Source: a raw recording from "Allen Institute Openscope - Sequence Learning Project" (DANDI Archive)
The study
Head-fixed mice on a running wheel passively watch three 2 s greyscale natural movie clips (A, B, C) while two-photon microscopy images several visual cortical areas, before, during and after training on the fixed order A-B-C. The collection was made to ask whether cortical neurons come to predict a learned sequence, and whether areas share this.

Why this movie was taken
One of many recordings, not chosen for what it shows. Female mouse 688426 (148 days; Cux2-CreERT2;Camk2a-tTA;Ai93) expresses GCaMP6f in upper-layer excitatory neurons, brighter when a cell fires. One plane in posteromedial visual cortex (PM), 155 µm deep, 67 min into a training session, in the random-order block after 500 A-B-C repeats; two earlier training sessions. Left: fluorescence. Right: dF/F against each pixel's clip median, 0 to +42%; decreases appear black, and speckle is noise. Clips or grey screen change every 2 s (grey from 0.8, 22.8, 34.8 and 54.9 s, the first two for 4 s). Running was recorded at about 6-15 s and 24-39 s. 142 frames, about 0.42 s apart, each averaging four raw frames, so fast events blur; 1.21 µm per pixel. Motion-corrected by the authors; smoothed; may be rotated or mirrored.

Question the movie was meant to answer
Which cells or regions change in fluorescence, when, and does this relate to the clips, grey screen or running?

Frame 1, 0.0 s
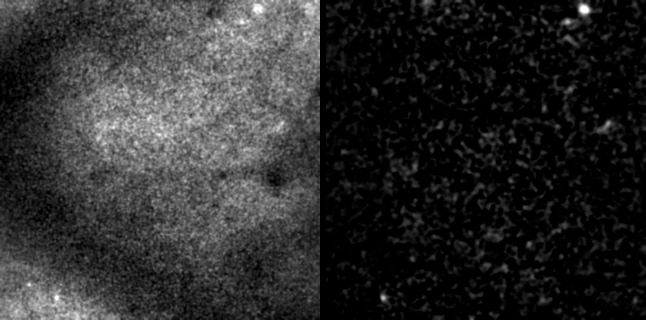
This is a thin sheet of upper-layer (layer 2/3) excitatory neurons in PM, a higher visual area that receives input from primary visual cortex and from other cortical and thalamic sources. When one of these cells spikes, calcium enters through voltage-gated channels and binds GCaMP6f. The reporter brightens within tens to hundreds of milliseconds and fades over several hundred more, so each flash is a delayed, smoothed trace of a spike burst. In other work, upper-layer cells fire sparsely, and both visual input and running can change their activity. After 500 A-B-C repeats, the random order tests whether cells respond to a clip's content, its learned place in the sequence, or the animal's behaviour.

At this moment a clip is still on screen, grey is 0.8 s away and no running is recorded. The population is mostly quiet: one soma-sized source at the upper edge is well above its own median, with weaker signals in an elongated source on the right and a small one at the lower left. These are probably neurons or their processes that fired recently, though one frame cannot tie them to the clip. The diffuse glow probably comes from out-of-focus dendrites and axons, and the broad dark bands are probably shadows of overlying blood vessels, so silence there is harder to judge.

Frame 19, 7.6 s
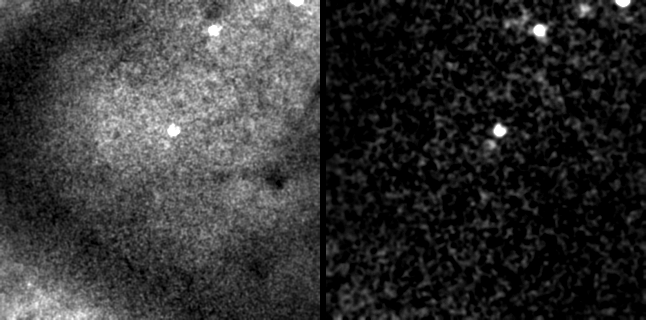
A few PM neurons have just fired strongly in the first second of clip C, which began at 6.8 s, while most of the layer stays quiet. A mid-field cell and one cut by the upper edge are already rising at 7.2 s. By 7.6 s both, with a third near the top, are far above their medians, so calcium probably entered during bursts of spikes within about the last second.

The order matters. The upper-edge source active at 0.0 s, about 1.2 s into clip A, and a near-top source that joined it at 0.4 s had both faded by 0.8 s. The first grey screen was silent. At 2.9 s, about 2.1 s after the clip had ended, a cluster in the upper-left corner lit up and then faded in place by 4.6 s, so firing does not require a clip. Clip A returned at 4.8 s, and the upper-edge cell of 0.0 s fired again at 5.9-6.3 s, at nearly the same moment of the clip. That could mark a preferred scene, but it is faintly up again at 7.6 s in clip C, so one repeat is only a hint.

Clip C and running, which began at about 6 s, overlap here, so either could drive the new cells, perhaps with running boosting a visual response. The slight background lift may be neuropil activity, but it is close to noise.

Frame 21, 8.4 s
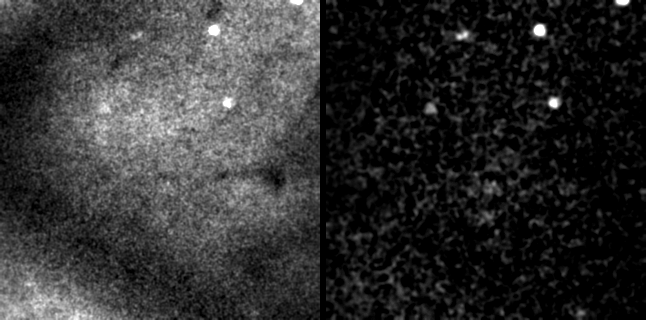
Activity is passing between individual PM cells within a single clip. The mid-field cell that fired by 7.6 s is weaker at 8.0 s and back near its median by 8.4 s, a decline that fits calcium clearance and GCaMP6f unbinding after a short burst. Meanwhile a neighbour, silent at 7.6 s, lights up at 8.0 s and stays bright. By 8.4 s a small paired source near the top and a fainter one to the left have also appeared.

The upper cell and the one cut by the edge stay strong throughout, so they probably kept spiking, though saturation of the dF/F display could hide some decay.

The clip has not changed since 6.8 s and the mouse is still running, so neither a clip change nor running onset directly times this turnover. Different cells may prefer different moments of the movie, as natural-movie responses do in other visual cortex recordings, but spontaneous or running-related firing could look the same without repeats of this clip.

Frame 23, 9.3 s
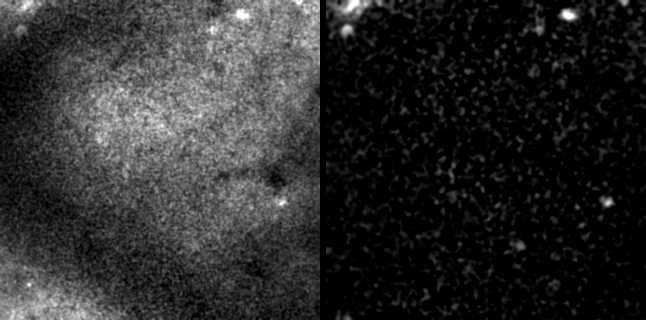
A different small set of PM neurons is now active as clip C gives way to clip B, at about 8.8 s, while running continues. Most cells active at 8.4 s are already near their medians at 8.8 s; the upper and edge cells fade more gradually. Since calcium signals lag spikes, that decline probably began before the new clip could act.

At 8.8 s three weak lower sources appear, and only one persists at 9.3 s. By then a cell near the top, one at the right beside a vessel-like dark spot and a cluster in the upper-left corner have lit up. That timing could fit a response to clip B, but part of the corner cluster also fired during grey, so activity there need not be clip-driven.

The second mid-field cell loses about two thirds of its signal in one frame. Over 0.4 s that is within reach of GCaMP6f decay once spiking stops. The quiet background does not shift sideways, so the turnover is more likely real firing than cells sliding out of view, though a very small change in depth would be hard to exclude.

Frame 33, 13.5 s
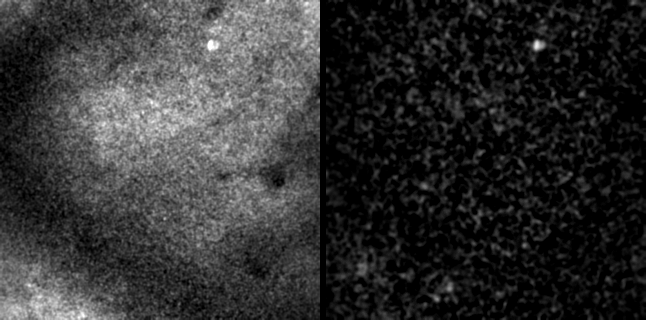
PM activity keeps passing through small groups of neurons, each tied to a part of the current clip, while running continues. During the rest of clip B the vessel-side cell peaks at 9.7 s, when a second right-hand cell and a small upper-left cell are also strong, and a lower-left source peaks at 10.1-10.5 s. The top cell stays strong to 10.1 s and then halves by 10.5 s, a normal rate of calcium clearance here.

Clip A starts at 10.8 s. A left-edge source, a lower neuron and a mid-field one light up within the first half second, early enough to be fast visual responses; the mid-field one is gone by 11.4 s, when the other two are still up.

The clearest event follows. A ring-shaped neuron near the top is strong by 11.8 s, about 1 s into clip A, and holds through 13.0 s before fading in place by 13.5 s, as expected for calcium clearance after a burst. Its position matches the source that was up at 0.4 s, late in an earlier clip A, although it did not fire clearly in the clip A at 4.8 s. A lower right cell strengthens from 12.2 to 12.6 s, late in the clip, and is gone by 13.5 s.

Running persists while the active cells change, so running alone does not set their timing; the clip's content is the better candidate.

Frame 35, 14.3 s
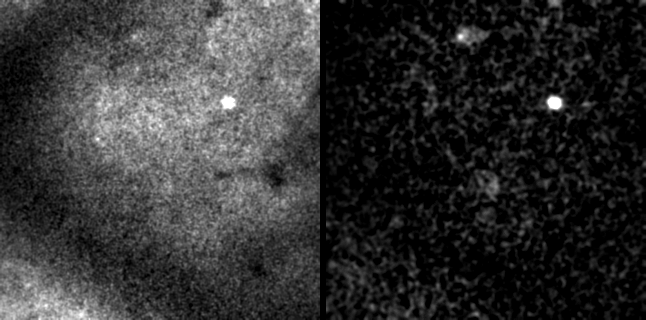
A single PM neuron dominates this interval, and it is the same one that fired late in the previous clip C. This cell goes from undetectable to far above its median by 13.9 s, about 1.1 s into the clip C that began at 12.8 s, and stays strong at 14.3 s. In the earlier clip C it lit up at 8.0-8.4 s, 1.2-1.6 s after onset. Firing again at the same moment of the same clip, and not in the clips between, makes a visual preference for a scene in clip C the most likely cause. Its persistence fits slow calcium clearance or further spikes.

Other cells repeat too. By 14.3 s the small paired source near the top and a faint ring-shaped cell are up, as both were at 8.4 s; the ring probably reflects GCaMP6f excluded from the nucleus. The upper cell that was so strong in the first clip C is only modestly raised at 13.9 s, the mid-field cell barely responds and the edge cell is silent, so responses vary from one showing to the next.

The near-top cell from clip A keeps weakening and is near its median by 14.3 s. Running continued through both showings of clip C, so it may still boost or permit these responses without timing them.

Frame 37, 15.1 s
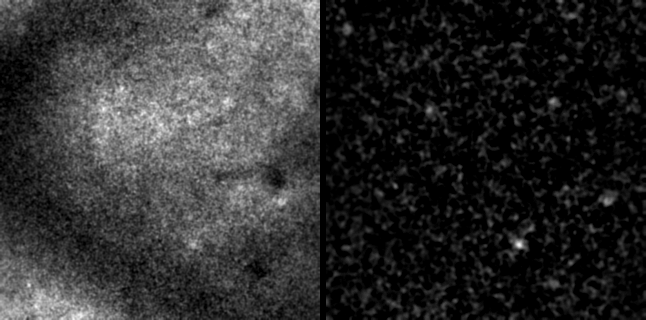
The neuron that dominated at 14.3 s has stopped firing strongly and is clearing its calcium. Its signal falls in place at 14.7 s and is only just above its median by 15.1 s, a stepwise fade over about 0.8 s that fits GCaMP6f decay after a burst. Because the loss starts before the change to clip B at 14.8 s, the new clip did not cause it.

The end of clip C and the start of clip B now bring back the same cells as six seconds earlier. At 14.7 s a left-side cell lights up, as it did at 8.4 s at the end of the first clip C, along with a small lower source with a streak nearby, perhaps part of a dendrite or axon, which matches two of the weak sources seen at 8.8 s. The left-side cell fades in place at 15.1 s and the lower source is nearly gone.

At 15.1 s a different lower cell and a weaker right-hand one are up. Both fired at 8.8-9.3 s, just after the previous clip B began. Running is ending now but was strong then, so a response to clip B explains both showings better than the change in running.

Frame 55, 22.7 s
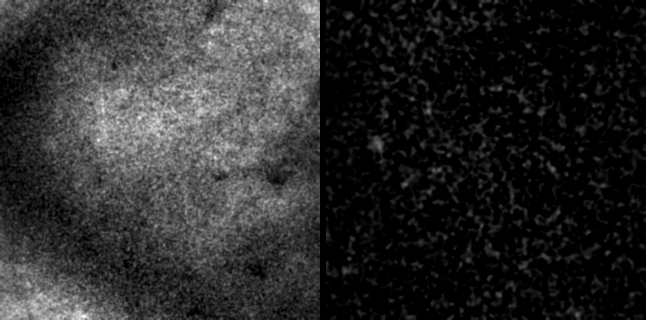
PM keeps answering each clip with the same cells after running stops, though with fewer of them. In clip B the vessel-side cell, weak at 15.1 s, is far above its median at 15.6-16.0 s and fading by 16.4 s, with the second right-hand cell and the upper-left cell beside the corner, the same trio as in the previous clip B. Two more sources toward the top are up at 16.8 s, just as that clip ends.

Two showings of clip A follow. Soon after the first begins, at 17.2 s, the left-edge source fires again and the lower neuron weakly, as at 10.9-11.4 s; then the layer is almost silent at 17.7 s. The ring-shaped near-top neuron fires at 18.1-18.5 s, 1.3-1.7 s into the clip, fades by 18.9 s, and fires again at 19.8-20.6 s, 1.0-1.8 s into the second showing. The upper-edge cell of 0.0 s joins it at 18.1 and 20.2 s, again at its own moment of clip A.

Clip C starts at 20.8 s. The mid-field neuron fires by 21.5 s, 0.7 s in, and the upper cell by 21.9 s, much as in the first clip C. The late neuron that dominated at 14.3 s stays silent, perhaps because it needs the running or arousal present before. A dimmer left-side source outlasts the others.

Running is therefore not needed for strong clip-timed bursts, and most of them have cleared before grey begins at 22.8 s.

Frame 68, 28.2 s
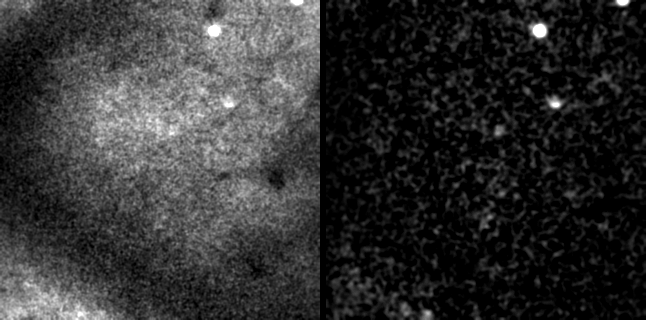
PM falls nearly silent as grey begins, then a few cells fire strongly around running onset with no clip on screen, so clip content cannot be their immediate drive. The left-side source is gone by 23.1 s. The upper-left cluster is faintly up at 24.0 s and far above its median at 24.4 s, about 1.6 s into grey and as running resumes, along with a weaker mid-field source. The cluster then fades over about 3 s, slower than the other cells, suggesting further spikes. Because it also fired in the first grey period before running, grey or spontaneous activity remains as plausible as running.

By 24.8 s the near-top neuron that answers clip C and the one cut by the upper edge are active together, holding at 25.2 s and near their medians by 26.5 s. This firing outside clip C, at running onset, suggests an input shared by both that is not visual.

Clip C begins at 26.8 s and its sequence returns. The mid-field neuron is up at 27.3 s as a ring, peaks at 27.8 s with the near-top neuron, and has weakened by 28.2 s, when the edge cell and the late neuron silent in the previous clip C fire. Its return with running fits a response that depends on both the clip and the animal's state.

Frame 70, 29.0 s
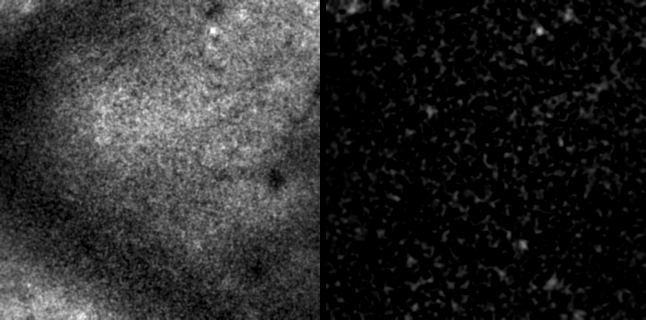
The group of PM neurons driven by clip C is going quiet as the clip ends, although the mouse is still running. The drop begins by 28.6 s, before clip B starts at about 28.8 s, so the new clip did not start it. The near-top neuron stays strong at 28.6 s, then is only modestly raised at 29.0 s, a fade in place that fits calcium clearance after its burst.

Its partner at the upper edge and the lower neighbour lose most of their signal in one frame. The lower neighbour fell as steeply at the same moment of the first clip C, so its spiking probably stops with the preferred scene and the calcium clears within a few hundred milliseconds; movement across the edge could still add to the edge cell's loss.

A left-side neuron appears at 28.6 s and fades by 29.0 s, its third burst in the last moments of clip C. Of two weak lower sources at 29.0 s, one was already faint at the end of clip C. The other also appeared just after clip B began at 8.8 and 14.8 s, so it is probably an early response to clip B. A faint upper-left signal is new.

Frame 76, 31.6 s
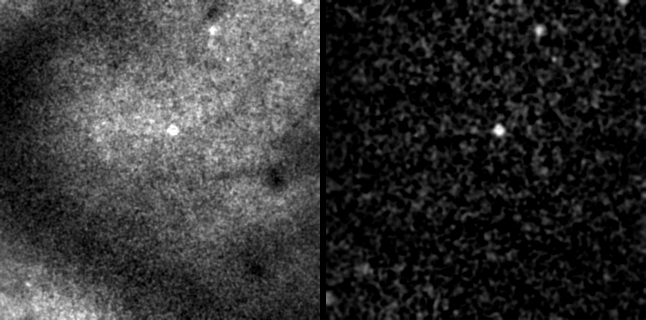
PM gives its third matching response to clip B, then its fifth to clip C, so content and moment within the clip set much of this firing. By 29.4 s, about 0.6 s into the clip B that began at 28.8 s, the vessel-side cell, the second right-hand cell and the small upper-left cell have lit up, as in the two previous showings. The top source is stronger than at 29.0 s, as it was in the clip B at 8.8 s. The second right-hand cell peaks at 29.9 s and fades in place through 30.3 s, while the vessel-side cell drops from strong to slight in one frame, both compatible with calcium clearance. At 30.7 s, as clip B ends, two sources toward the top appear that were also up at 16.8 s, at the end of the previous clip B.

Clip C starts at about 30.8 s. The upper-edge source is strong at 31.1 s, and the mid-field neuron grows from weak at 31.1 s to strong at 31.6 s, joined by the near-top cell, as in earlier showings of clip C. Here clip C follows clip B, as in the learned order; before, it followed clip A or grey. The mid-field cell fires either way, so its response does not depend on the trained predecessor.

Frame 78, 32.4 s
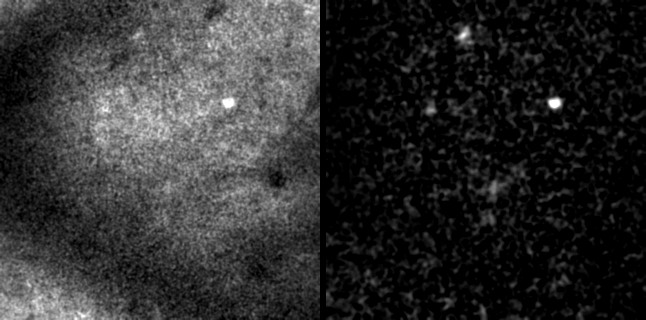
Firing in PM passes to the neuron that follows in clip C. This cell, up and to the right of the mid-field neuron, goes from undetectable at 31.6 s to far above its median by 32.0 s, about 1.2 s into the clip, and is still strong at 32.4 s. It fired at this point in the three earlier showings of clip C that came during running, at 8.0, 13.9 and 28.2 s, but not in the one without running at 20.8 s. A preference for this part of clip C, enabled by running or the arousal that goes with it, is the simplest reading. Its persistence in place fits a spike burst with slow calcium clearance or further spikes.

The near-top cell weakens at 32.0 s and is near its median by 32.4 s. The mid-field neuron falls to near its median in one frame; it has faded within two or three frames in earlier showings too, so calcium clearance suffices.

The small paired source near the top is up by 32.4 s, as it was at 8.4 and 14.3 s, and the left-side cell of the end of clip C is faintly up with it. A left-edge source low in the field is strong only at 32.0 s, so edge movement could explain it.

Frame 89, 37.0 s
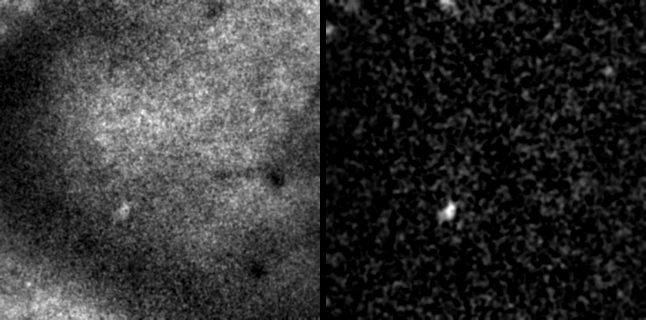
PM repeats its clip B response, then a few cells fire in grey. In the clip B that began at 32.8 s, the top cell, the vessel-side cell and the small upper-left cell rise at 33.2 s and are stronger at 33.7 s, their fourth such response apart from the top cell, which was missing at 15.6 s. The top cell holds through 34.1 s while the vessel-side cell is already fading. They are low by 34.5 s, before grey, so grey did not silence them. Another source, up at 34.5 and 34.9 s, also appeared at the end of two earlier showings of clip B, so its glow in the first moments of grey is probably left over from the clip.

The upper-left cluster fires by 35.3 s, about 0.5 s into grey, and fades through 37.0 s. It or its immediate neighbourhood has now been active in all three grey periods, but at different delays, about 2.1 s, 1.6 s and 0.5 s, and also during a clip at 9.3 s. Any link to grey is therefore loose. A left-side neuron also fires at 35.3 s and fades in place by 36.2 s, fitting calcium clearance.

At 37.0 s, a lower neuron is strong just 0.2 s after the start of clip A, with the left-edge source. Both were quiet at 36.6 s and both fired in the first half second of clip A at 10.8 and 16.8 s, so this is most likely a fast visual response.

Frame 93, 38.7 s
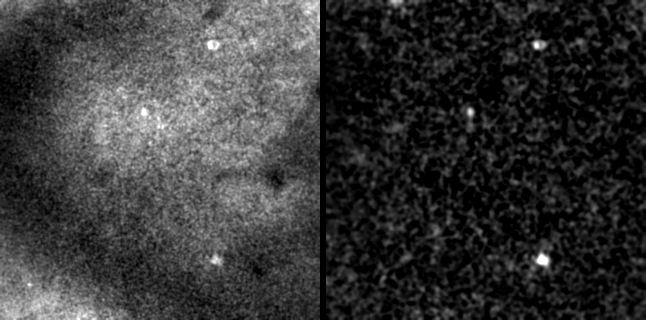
PM neurons fire one after another in the order set by clip A. The lower neuron active at 37.0 s weakens in place at 37.4 s and is near its median by 37.9 s, as expected for calcium clearance after a short burst at clip onset.

The ring-shaped neuron near the top is up at 37.9 s, about 1.1 s into the clip, far above its median at 38.3 s, and partly down by 38.7 s; the ring is probably GCaMP6f excluded from the nucleus. It fired at the same point in the showings of clip A at 10.8, 16.8 and 18.8 s, two of them without running. A lower right neuron, faint at 38.3 s and strong by 38.7 s, also peaked late in the clip A at 10.8 s. It was at most faint in the two resting showings, so running may strengthen it. A small mid-field source also strengthens, perhaps a soma partly in plane or a dendrite; it has no earlier match and could be spontaneous.

The recurring order fits neurons with different preferred moments within one movie, as other work describes in mouse visual cortex, including area PM (PMC10619982). With each cell briefly active, the group could together mark how far the clip has run.

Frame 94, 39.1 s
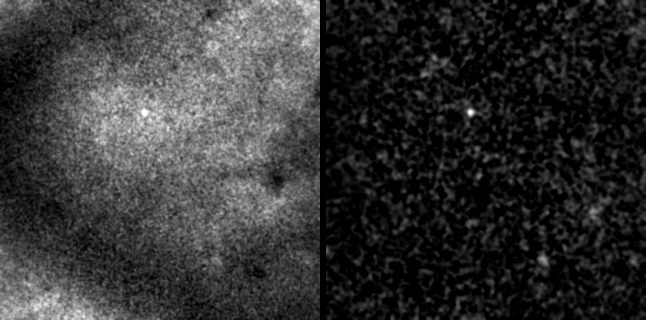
The burst of firing late in the old clip is dying away in PM, and no strong new response has followed the clip change at about 38.8 s. The lower right neuron, far above its median at 38.7 s, is only modestly raised in the same place at 39.1 s, and the ring-shaped neuron near the top has finished its fade to near its median. Both declines fit calcium clearance after spiking stopped. Running is also ending at about this time, so less drive linked to running, or a small shift in depth, could contribute.

The small mid-field source stays put and is slightly stronger and more compact. It probably received further spikes, and its persistence argues against a large shift of the imaging plane. Because it was already active before the change, the new clip did not start its activity.

With only about 0.3 s of the new clip elapsed, a slower response could still follow. A faint right-side signal is close to noise.

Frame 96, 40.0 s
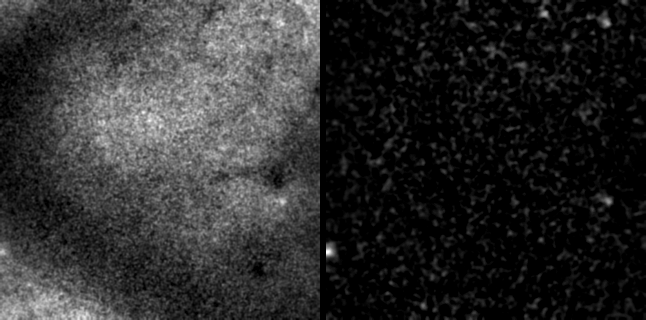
The usual PM cell answers clip B again, about 0.7 s after onset and with running just ended. By 39.5 s the right-side neuron beside the vessel-like dark spot is far above its median, and by 40.0 s it is only modestly raised in the same place, a short spike burst followed by calcium clearance. It has now fired in the first second or so of all five showings of clip B, and its burst here is nearly as strong as during running, so running is not needed. The second right-hand cell and the small upper-left cell, which usually join it, stay at or near their medians this time, so the response is narrower.

A source low on the left edge is strong at 39.5 s and stays so, perhaps through further spikes. It lies well above the edge source of 32.0 s, so it is probably a different cell. An upper-edge source is strong at 39.5 s and much weaker at 40.0 s; this cell fires mostly in clip C, and movement across the edge could contribute. Two weak top sources follow.

The mid-field source is nearly lost by 39.5 s. The field shows no sideways shift, and a small compartment can clear calcium within a frame, so that loss does not require movement.

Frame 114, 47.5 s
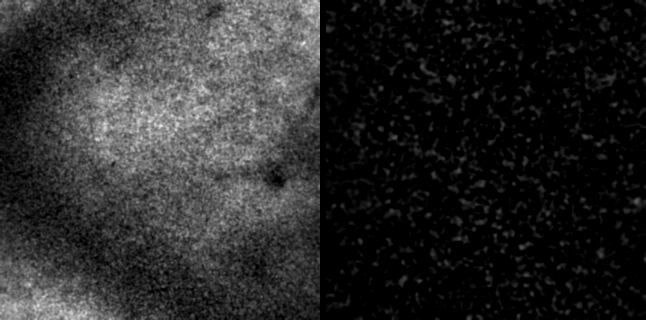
PM keeps responding to the clips after running ends, but through few cells with brief bursts separated by silence. As clip B ends, a source near the top is up at 40.4-40.8 s, as it was at the end of the showings at 14.8 and 28.8 s. In the clip C from 40.8 s the mid-field neuron is far above its median at 41.7 s, 0.9 s in, and the near-top one at 42.1 s, with the upper-edge cell. The late cell of clip C stays silent, as in the earlier showing without running.

In the clip A from 42.8 s the upper-edge cell first seen at 0.0 s fires strongly at 44.2 s, 1.4 s in, with a right-side neighbour that was also up at 0.0 s, and the ring-shaped near-top neuron follows weakly. In the clip B from 44.8 s the vessel-side cell fires at 45.4 s, at about half its former strength, and the end-of-clip source at 46.7 s. The left-edge cell then marks the start of clip A at 47.1 s, and 47.5 s is quiet.

Clip content therefore still sets when these cells fire, while the number and strength of responses have dropped. Lower arousal after running is plausible, and adaptation to repeated clips could add to it. Running does not simply raise activity in PM: in a large survey its average correlation with running was often negative (PMC8967903), and the upper-edge cell here is stronger without running than in either clip A shown during sustained running.

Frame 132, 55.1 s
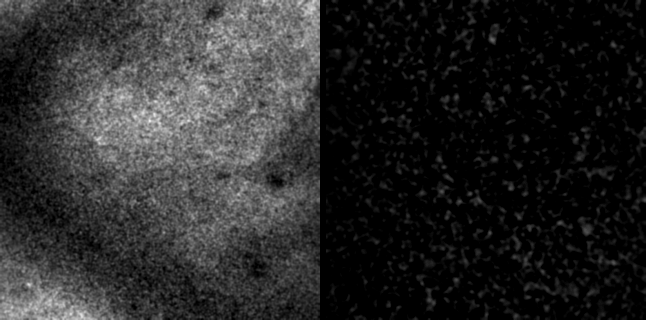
PM keeps a thin but orderly response to the clips without running. In the clip A from 46.8 s the upper-edge cell and its right-side neighbour fire at 48.0-48.4 s, 1.2-1.6 s in. In the next clip A, from 48.8 s, the left-edge cell comes first at 49.2 s, the upper-edge cell follows at 50.1-50.5 s with the same neighbour, and the ring-shaped near-top neuron is up at 50.5 s. This is the same order as in earlier showings of clip A.

In the clip B from 50.9 s the vessel-side cell is only modestly up at 51.3-51.7 s, its weakest response so far, and the low left-edge cell of 39.5 s follows at 51.7-52.2 s. When clip A returns at 52.9 s the left-edge cell fires at 53.0 s, but the near-top and upper-edge cells that usually come later stay near their medians. Timing therefore holds while strength falls, which fits waning arousal or adaptation to the repeated clips; this movie cannot separate them. The slow background fall by 53.9 s could be lower neuropil activity, but it is near noise.

At 55.1 s, only 0.2 s into grey, no strong response is visible, including in the upper-left cluster. That is too early to test its loose link to grey.

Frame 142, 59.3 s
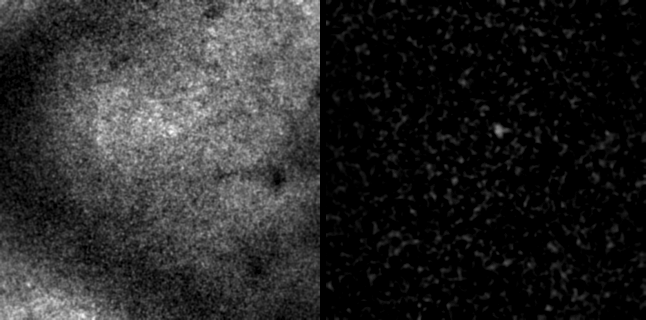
PM breaks its quiet with two strong bursts that belong to clip C, with no running recorded. Grey from 54.9 s brings no strong firing in any frame. The upper-left cluster shows at most a faint signal near noise at 56.0-56.4 s, further weakening its link to grey.

The layer is still quiet at 57.2 s, about 0.3 s into clip C. The mid-field neuron is far above its median by 57.6 s, 0.7 s in, when the near-top neuron is just rising; by 58.1 s the near-top neuron has overtaken it. This is the order seen in earlier showings of clip C, with and without running, and chance spontaneous firing is now an unlikely explanation. The late cell stays silent, as in both earlier showings at rest.

The top neuron fades in place by 58.5 s and the mid-field neuron is near its median by then, both fitting calcium clearance. Clip C starts again at 58.9 s, and the mid-field neuron is modestly up in the same place at 59.3 s, 0.4 s in. It had begun to rise this early in several showings before, so this is most likely the start of another visual response.

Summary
Upper-layer excitatory neurons in PM fire sparsely, and the same cells return at the same moments of the same clips. Spike bursts admit calcium, GCaMP6f brightens, and most signals fade in place within about a second.

Clip C recruits a mid-field neuron about 0.7-1.0 s in and a near-top one at about 1.1-1.4 s. With running, a third follows at 1.1-1.6 s (8.0, 13.9, 28.2, 32.0 s). Clip B recruits a cell beside a vessel at 0.6-1.1 s in all seven showings. Clip A recruits a left-edge cell within half a second of onset and a ring-shaped neuron at 1.0-1.8 s. Grey was mostly quiet, but an upper-left cluster fired at 2.9, 24.4 and 35.3 s, and near-top and upper-edge cells fired at 24.8 s. Firing thinned after running stopped near 15 s, was denser from 24 to 39 s, and was sparse but still clip-timed from 40 s to the end.

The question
The movie answers it well for clips and in part for running. Which clip is on, and how far it has run, explains most of the bright events. The mid-field neuron rose in all seven full showings of clip C, though only weakly in the second, and in no clip A, clip B or grey. It fired whether A, B or grey came before, so it does not need the learned predecessor. Shuffling the clip labels, or shifting the traces in time, does not reproduce the pattern. Running is associated with more firing: the active area during clips was roughly four times larger with running than without. Yet strong bursts came without it (21.5, 41.7, 57.6 s), some cells depended on it, and an upper-edge cell in clip A was stronger without it. Late rest was also quieter than early rest, so adaptation or arousal may add to this. In another recording of PM in this mouse, with almost no running and the fixed order, many cells also followed the clips. Prediction is not tested here: few transitions matched the learned order, and running was not balanced across them.

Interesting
1. Neurons tile each clip in a repeatable order (for clip C: 7.2-8.8, 27.3-28.6 and 31.1-32.4 s). A sparse code for the moment within a movie would fit, as described elsewhere in visual cortex (PMC10619982). Confidence is high for the recurrence. Align every showing at full frame rate and ask whether elapsed time can be read from the population.

2. One neuron fired late in clip C in all four showings with running and in none of the three full ones without. It may combine visual input with an arousal or locomotor signal. Confidence is moderate, since rest and time in the block are partly confounded and in a large survey PM activity was often negatively related to running (PMC8967903). Compare many running and resting showings of clip C, with pupil size.

3. The upper-left cluster fired in three grey periods but not the fourth (54.9 s), at delays of about 2.1, 1.6 and 0.5 s, and also early in one clip B (9.3 s). It may respond to the missing clip or to running, or fire spontaneously. Confidence is low. Separate its cells and average many grey onsets, matched for running.

